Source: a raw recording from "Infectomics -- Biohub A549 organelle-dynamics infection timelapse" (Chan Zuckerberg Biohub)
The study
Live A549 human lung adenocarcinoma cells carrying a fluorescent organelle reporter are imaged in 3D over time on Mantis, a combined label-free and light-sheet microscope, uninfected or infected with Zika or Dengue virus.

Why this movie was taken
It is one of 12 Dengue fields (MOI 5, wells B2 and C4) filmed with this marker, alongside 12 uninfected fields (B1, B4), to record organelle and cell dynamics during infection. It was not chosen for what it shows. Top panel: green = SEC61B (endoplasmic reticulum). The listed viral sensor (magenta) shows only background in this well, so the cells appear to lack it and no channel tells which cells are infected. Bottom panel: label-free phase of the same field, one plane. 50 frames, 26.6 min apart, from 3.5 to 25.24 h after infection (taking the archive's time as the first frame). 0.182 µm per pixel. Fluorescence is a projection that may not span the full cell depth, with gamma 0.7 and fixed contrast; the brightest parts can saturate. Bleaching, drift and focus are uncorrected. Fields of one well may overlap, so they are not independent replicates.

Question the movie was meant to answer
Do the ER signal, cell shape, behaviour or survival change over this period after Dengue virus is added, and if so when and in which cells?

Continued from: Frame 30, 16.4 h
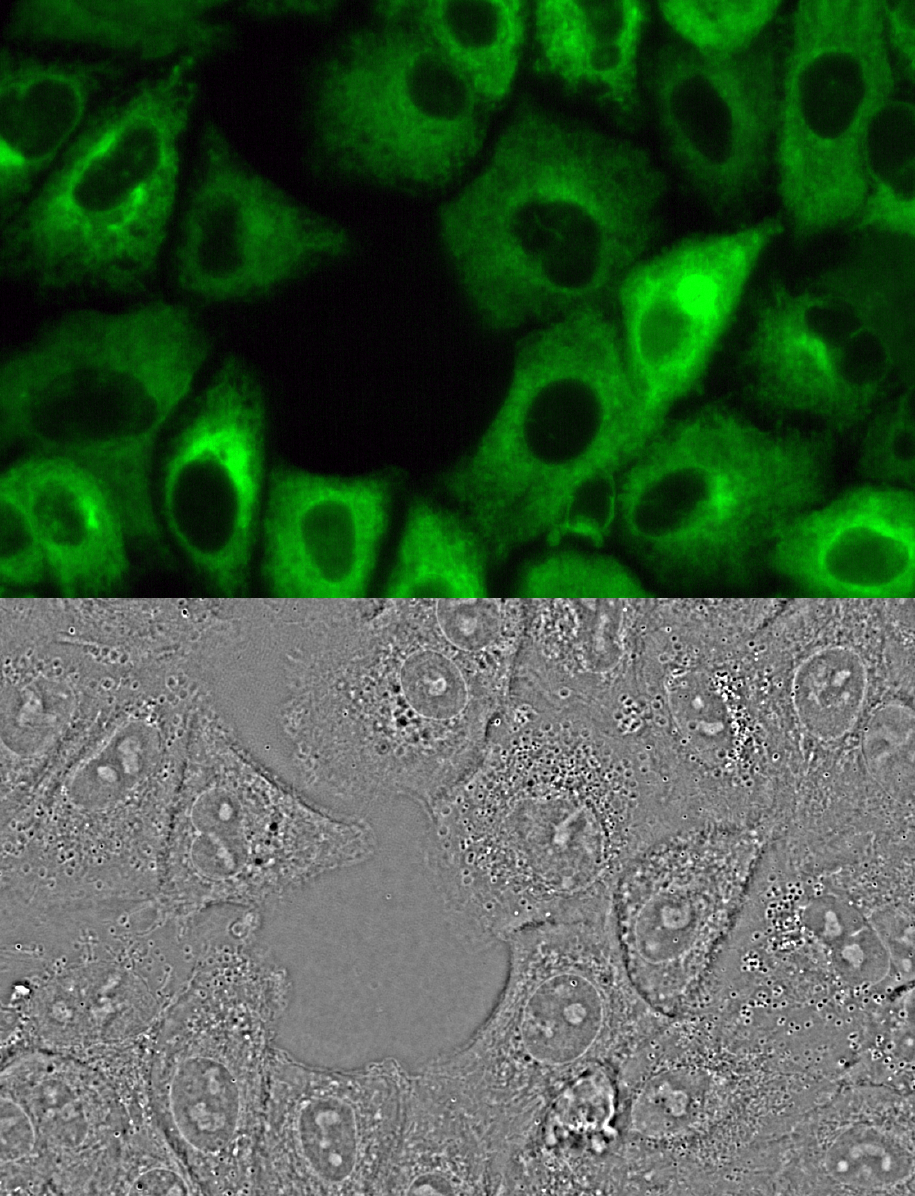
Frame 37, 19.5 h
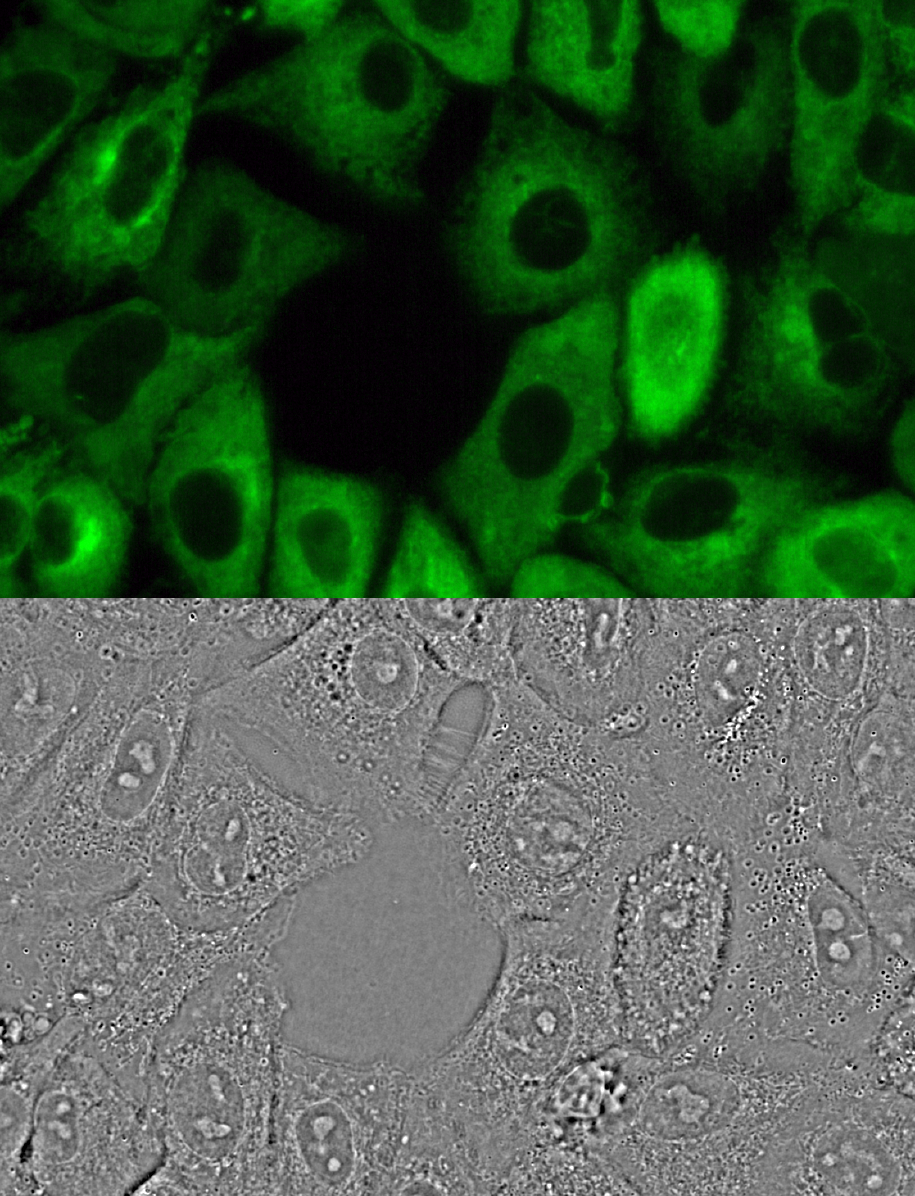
The brightest A549 cell loses its dense ER patch while contracting, which weakens the patch as evidence for a stable Dengue-induced compartment. The patch shows darker holes at 16.8 h, shrinks as the pointed end retracts, with only a small remnant left at 18.1 h, and is indistinct by 18.6 h. SEC61B signal then increasingly obscures the nucleus, probably because the compact cell is thicker and ER lies above or below it. A nucleolus is still visible in phase, and this change takes hours, unlike the rapid mitotic roundings. The beaded margin could be small blebs or adhesion remnants; stress or early death is possible, but the cell remains attached and intact.

ER concentrations also fade beside several other nuclei, one between 19.0 and 19.5 h, so dispersal or a focus change could contribute. The granule-rich former daughter's granules scatter from their perinuclear cluster.

Thin lamellae now cover most of the gap's upper arm. Behind the upper cell, a small opening crossed by fine strands appears at 19.0 h, probably where migration stretches its contact with the large gap-edge cell.

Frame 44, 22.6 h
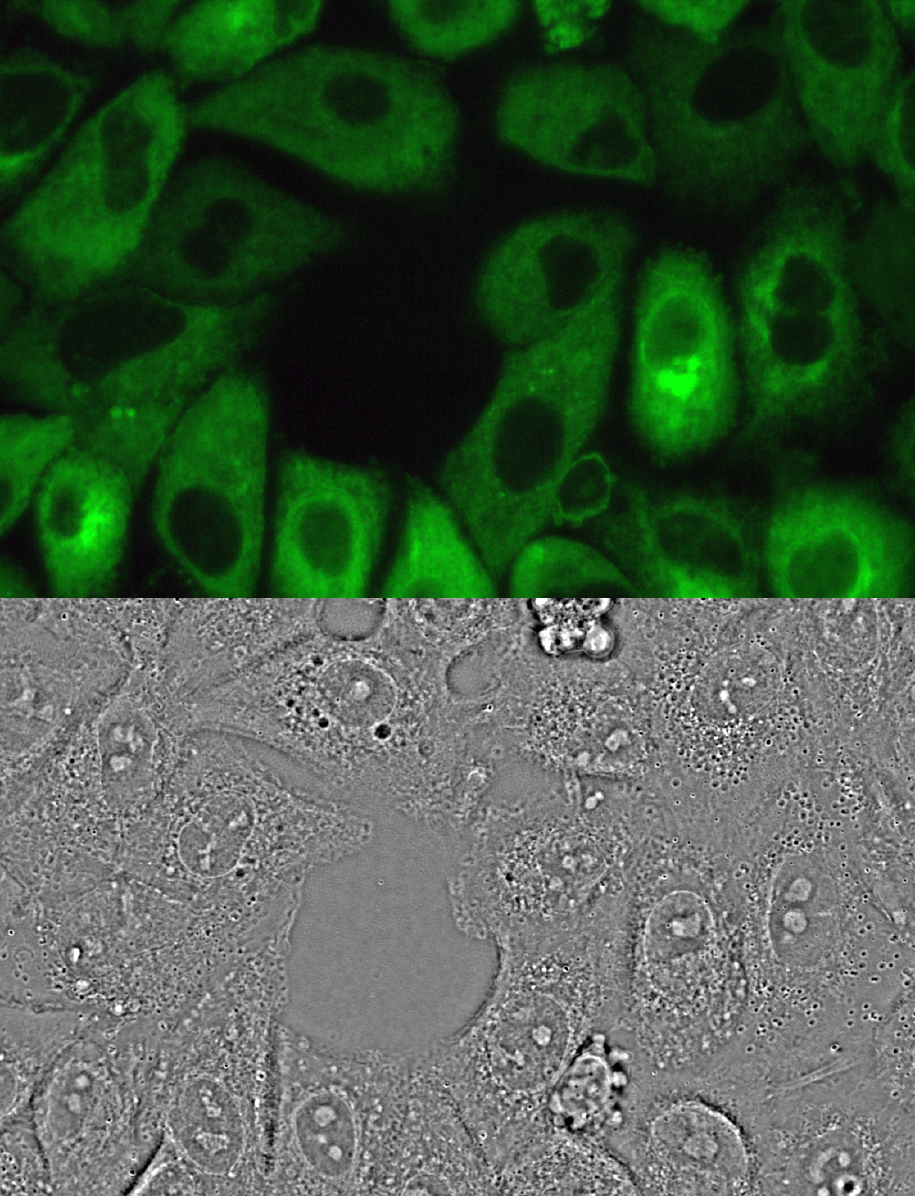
The large gap-edge A549 cell divides, showing that some cells still complete mitosis more than 20 h after virus addition. It is spread with an intact nucleus at 20.4 h, draws in with its nuclear outline lost at 20.8 h, and is two rounded daughters by 21.2 h. A thin bridge joins them and nuclei are visible at 21.7 h. By 22.6 h both have spread, so the gap reopened by rounding is narrowing again.

The brightest cell shows a dense SEC61B patch beside its nucleus again from 19.9 h, enlarging to about 70 µm² by 21.2 h and persisting through 22.6 h, while its nucleus becomes clear again. This patch lies on the opposite side of the nucleus from the one that faded. Either the nucleus and one ER compartment changed places while the contracted cell hid both, or a second concentration formed, so continuity is not shown. Dengue remodelling, overexpression or ER stress remain possible.

A cell at the top edge is spread with a nucleus at 20.8 h and a compact cluster of SEC61B-positive blebs by 21.2 h. With no daughters visible by 22.6 h, death is more likely than mitosis, but it is cut off by the field edge and its infection status is unknown.

In the granule-rich former daughter, SEC61B outlines a figure-of-eight, favouring a lobed nucleus.

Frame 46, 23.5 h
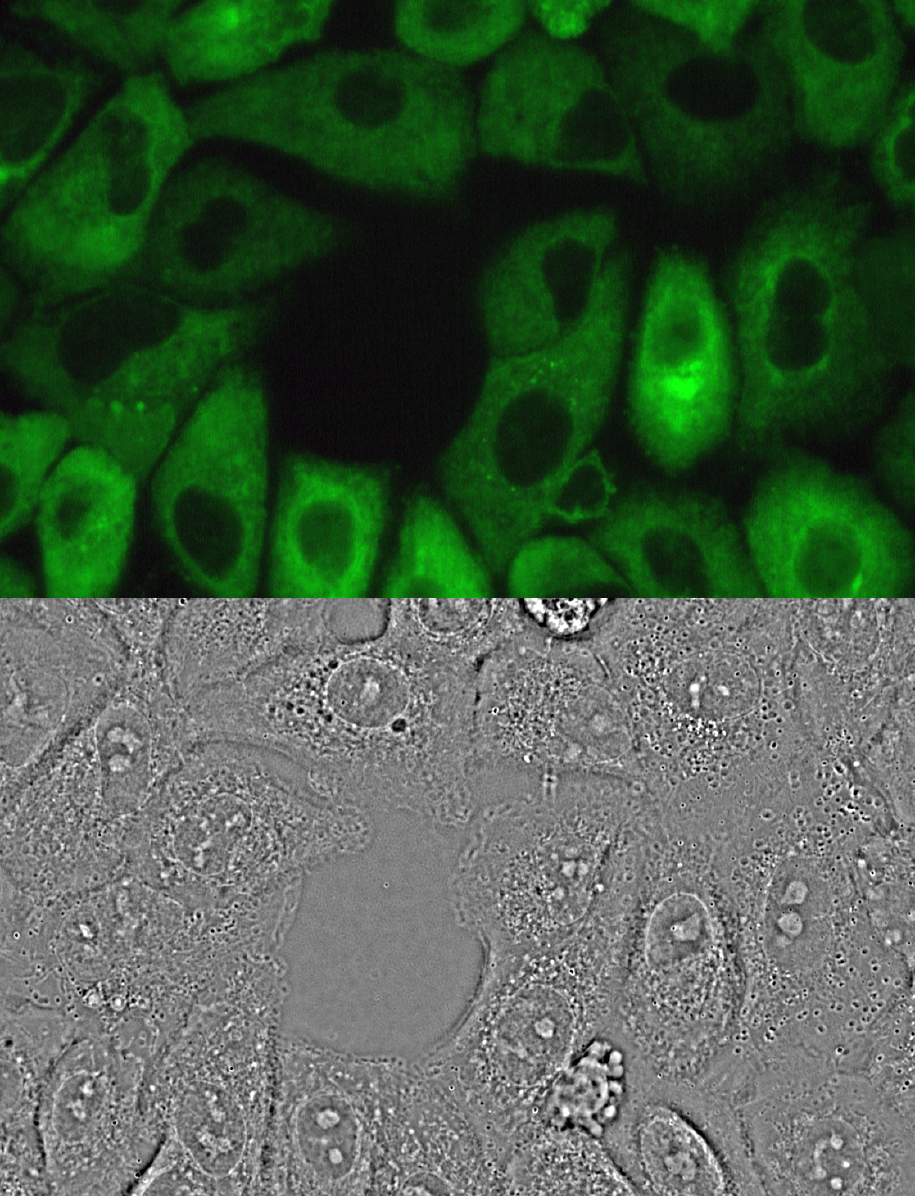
The A549 cells keep spreading and sealing contacts, with no new response that can be tied to Dengue. The upper of the latest daughters extends ER-filled cytoplasm toward the upper gap cell; the small opening between them shrinks to a narrow slit by 23.0 h and is closed by 23.5 h, when their ER-rich bodies meet. The lower daughter seals against the gap-edge cell below it, smoothing the indentation there. A pair of thin strands still spans the cleft between the daughters, either an unresolved division bridge or retraction fibres. The main gap hardly narrows.

The brightest cell keeps its dense juxtanuclear SEC61B patch, supporting an ER concentration that lasts for hours, although its cause is still unresolved. Its nuclear rim sharpens at 23.0 h and blurs at 23.5 h, as ER detail changes in other cells too, so focus is probably shifting. The lower-left cell's one-sided ER concentration fades in the same frame, so that fading may also be focus.

In the granule-rich former daughter, the line dividing the nucleus nearly disappears, favouring a cleft or fold in one nucleus over two separate nuclei. The compact top-edge cell shows no daughters, still favouring death.

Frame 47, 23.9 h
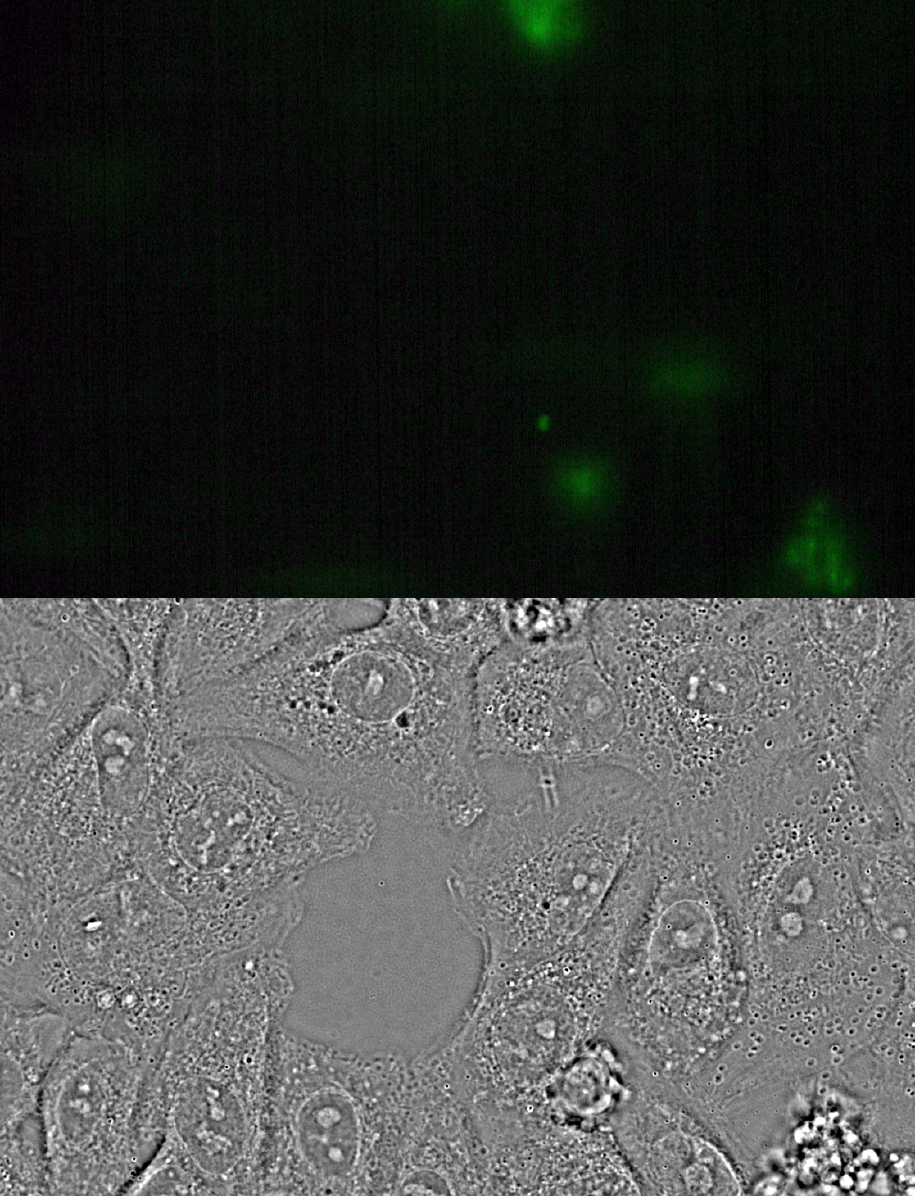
A spread A549 cell at the lower right collapses and is probably dying by apoptosis. At 23.5 h it was flat, with ER around a clear nucleus and visible nucleoli; one frame later, phase shows a heap of round blebs with no recognisable nucleus, and SEC61B marks separate lobes. Earlier mitotic roundings gave smooth discs, so division is unlikely. Detachment of the actin cortex from the membrane, driven by actomyosin contraction, would explain the blebbing. Dengue can kill cells, but so can other stresses, and this cell's infection status is unknown.

The near-total loss of SEC61B elsewhere is not ER loss: phase shows neighbours intact, so the fluorescence focus has probably moved above the sheet. What remains comes from tall structures: the dying cell, the compact top-edge cell, the bleb cluster and, faintly, the brightest cell. The last supports its being thick, but its dense ER patch cannot be assessed here.

The gap stays open and its bordering cells remain attached.

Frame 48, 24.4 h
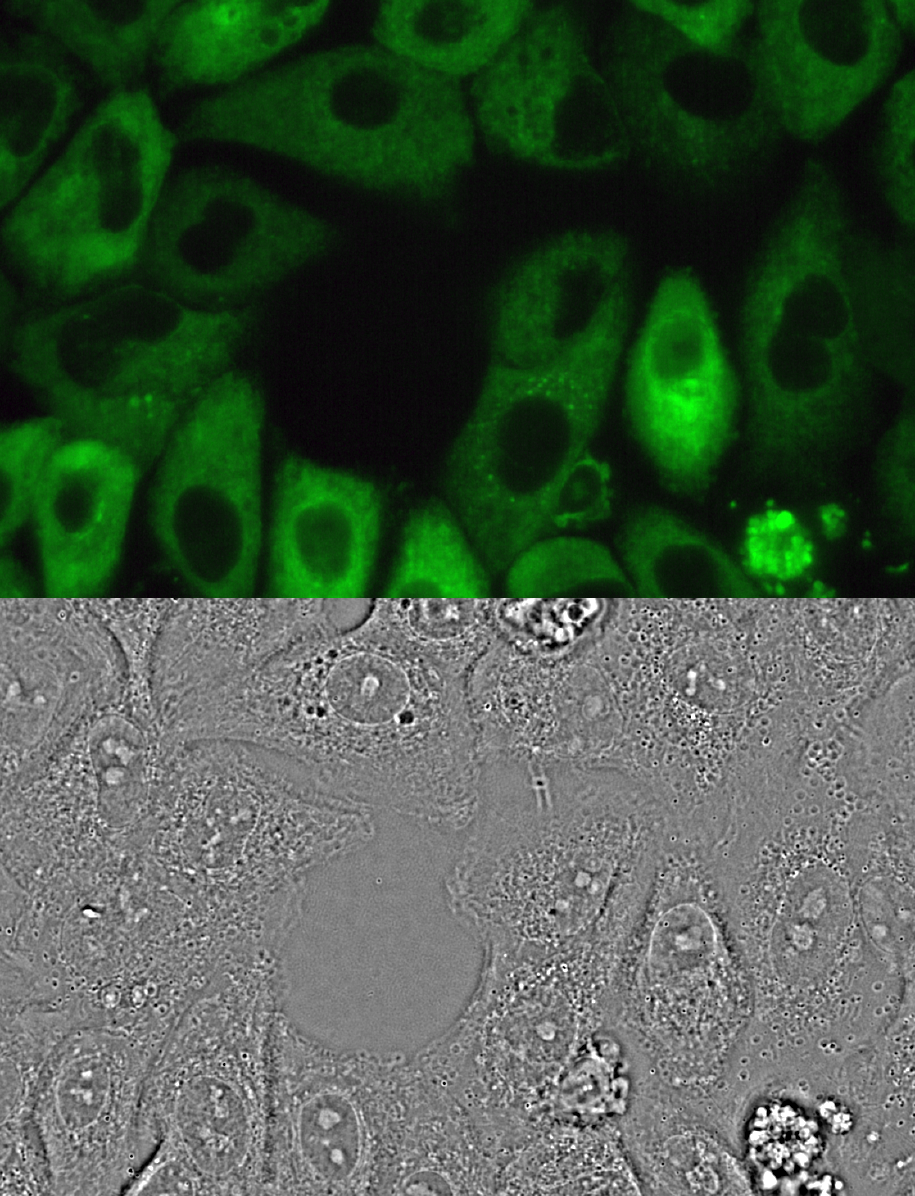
The dying lower-right A549 cell has broken up into a compact cluster of round bodies with several detached fragments beside it, strengthening the case for apoptosis. SEC61B is bright in many of these pieces, so ER is being parcelled into them, and phase shows no nucleus. It went from spread to fragmented in about two frame intervals, but its infection status is still unknown.

SEC61B returns throughout the sheet, confirming that the preceding loss was a focus failure. The brightest cell still concentrates ER beside a clear nucleus, now over a broader, less sharply bounded area than at 23.5 h, so the concentration outlasts the shift, with its cause unresolved. The top-edge bleb mass is plain in phase but not in SEC61B here, probably because it sits above the imaged ER, as expected for a dying, lifting cell.

SEC61B again divides one nucleus into two lobes, so the line's near-disappearance at 23.5 h was probably focus-dependent and weak evidence for a single nucleus. The large gap stays open.

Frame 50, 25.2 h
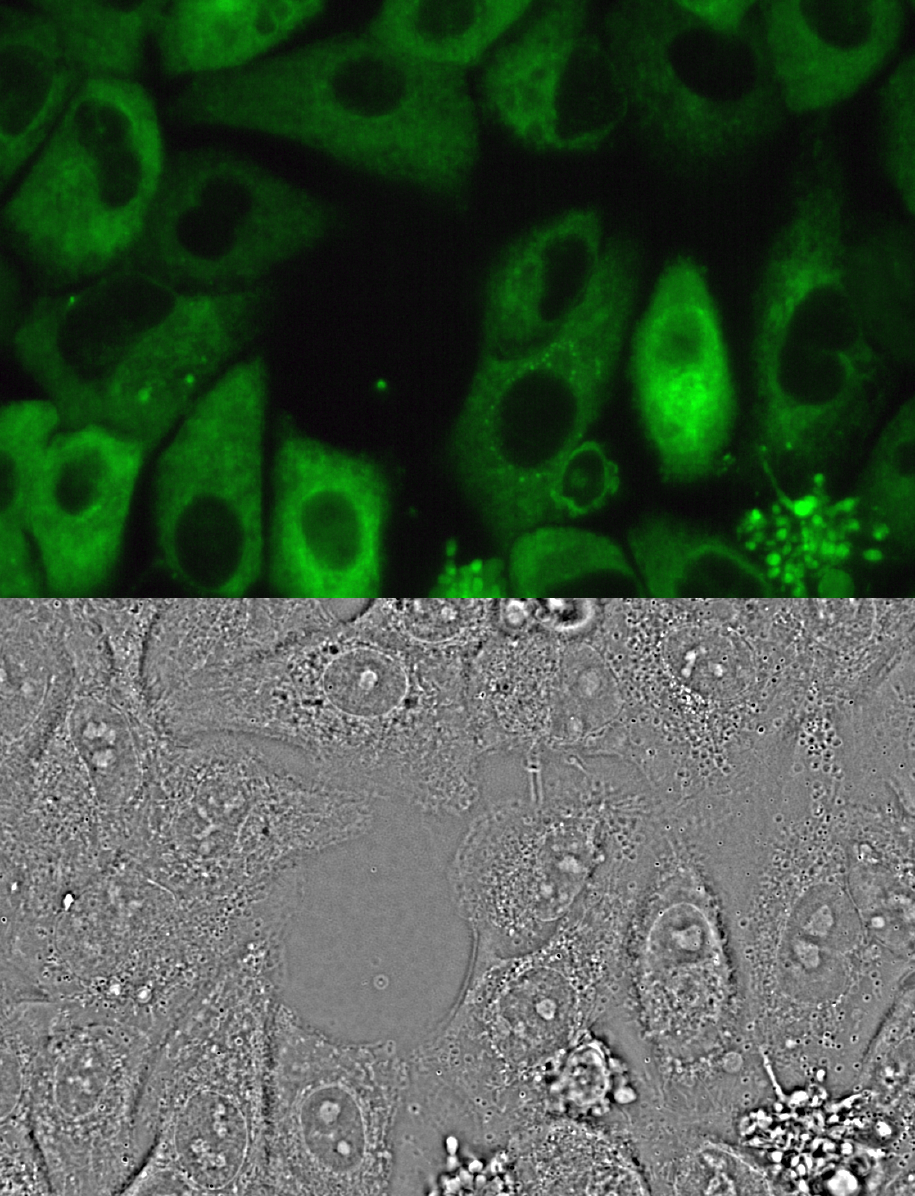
A second A549 cell at the lower edge is now dying, probably also by apoptosis. It was spread and ER-rich at 24.4 h, but by 24.8 h it has collapsed into SEC61B-positive blebs that persist at 25.2 h, although the field edge cuts it off. The first dying cell scatters into many separate ER-containing bodies and extends a thin spike, resembling the beaded protrusions that shed fragments from apoptotic monocytes [PMC4490561]. Intact neighbours lie between the two cells.

With the top-edge cell, this makes three probable deaths since about 21 h. Two other fields of this Dengue well also show cells breaking into blebs, from about 18 h, while three uninfected fields show no comparable breakdown. Delayed Dengue toxicity is therefore favoured, but the fields of each condition share one well and no dying cell is shown to be infected.

The brightest cell remains attached, with its ER concentration still broad and its nuclear rim less sharp, so a compact Dengue compartment is still unproven. In the cell to its right, SEC61B enters the nuclear profile from one side while the lobes stay joined, favouring a deep cleft over two nuclei. The gap remains open.

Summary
These A549 cells form a motile, cycling epithelial sheet whose ER, marked by SEC61B, follows changes in cell shape. From 3.5 to about 20 h, actin-rich lamellae probably lead the cells into an open gap and ER extends in behind them. The cell-free area in the field shrinks from about 5,200 to 1,100 µm², briefly reopens when a border cell divides at 20.8–21.2 h, and is about 1,100 µm² at 25.2 h.

Cells round up, divide and respread at about 5.7–6.6, 9.3–10.2, 13.7–14.6 and 20.8–22.6 h, and probably at 10.6–11.5 h at the field edge. ER surrounds daughter nuclei again within roughly an hour. The brightest cell builds a dense ER patch beside its nucleus from about 14.1 h and loses it as it contracts by 18.6 h. From 19.9 h a patch lies on the opposite side of the nucleus, broadening by 24.4 h.

Late in the movie, a top-edge cell becomes a bleb cluster by 21.2 h. Two spread cells then collapse into ER-containing bodies at 23.9 and 24.8 h, probably by apoptosis. Most other cells stay attached.

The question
The movie answers partly: it shows when cells change, and comparison fields help, but no marker identifies infected cells. Survival changes most clearly, with three probable deaths after about 21 h (23.9–25.2 h best). Two other fields of the same Dengue well also show bleb-forming deaths, from about 18 h; in sampled frames of three uninfected fields cells round up and divide but none breaks up this way. This favours late Dengue toxicity, with only one well per condition compared. Shape and behaviour change through migration and division, both continuing late (6.6, 10.2, 21.2 h), so exposure did not halt them across the field.

The best local ER candidate is the brightest cell's patch (16.4, 23.5 h). Overall SEC61B also dims: mean signal in cell-covered area falls to about 0.4 of its starting value here and in the two other Dengue fields, against about 0.55–0.7 in the three uninfected fields. The difference fits a Dengue effect, but bleaching, crowding and well-to-well differences are not excluded, and an ER reporter brightened during Dengue infection in U2OS cells [PMC9640912]. The 23.9 h loss is defocus.

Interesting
1. The brightest cell concentrates ER beside its nucleus for hours, and the concentration appears first on one side and later on the other. Zika and Dengue viruses gather ER into perinuclear compartments, rising from about 16 h for Zika [PMC10754076], so Dengue remodelling fits in place and time; stacked membrane from SEC61B overexpression or cell thickness could also do it. By eye, similar bright patches occur in several cells of the other Dengue fields and look less compact or absent in uninfected ones, although one uninfected field has cells with one-sided ER. The concentration is fairly certain, its cause is not. Staining for dsRNA and NS3, with correlative electron microscopy, would separate these; uninfected cells of matched brightness are the control.

2. Granules seen in phase become sparser, by about 40% per cell area between 3.5–5.3 and 22–23.5 h. One uninfected field falls as much, another less and a third does not fall, and the other Dengue fields do not fall consistently, so nothing here links the loss to Dengue-induced lipophagy, which is known from other work [PMC3185800]. Spreading, normal turnover or the single focal plane could explain it. Lipid-droplet and lysosome dyes, followed in both conditions, would test it.

3. The granule-rich former daughter carries an ER-bordered, two-lobed nucleus from soon after its 6.6 h division, but its mother's nucleus was already divided by an ER line at 4.8 h. The lobing therefore predates this mitosis and may be a recurring trait of the lineage rather than a fault of one nuclear reassembly. I moderately favour a deep cleft over two nuclei. Lobed nuclei also occur in the uninfected fields, so Dengue is not needed to explain it. Lamin and DNA imaging in 3D through mitosis would decide.

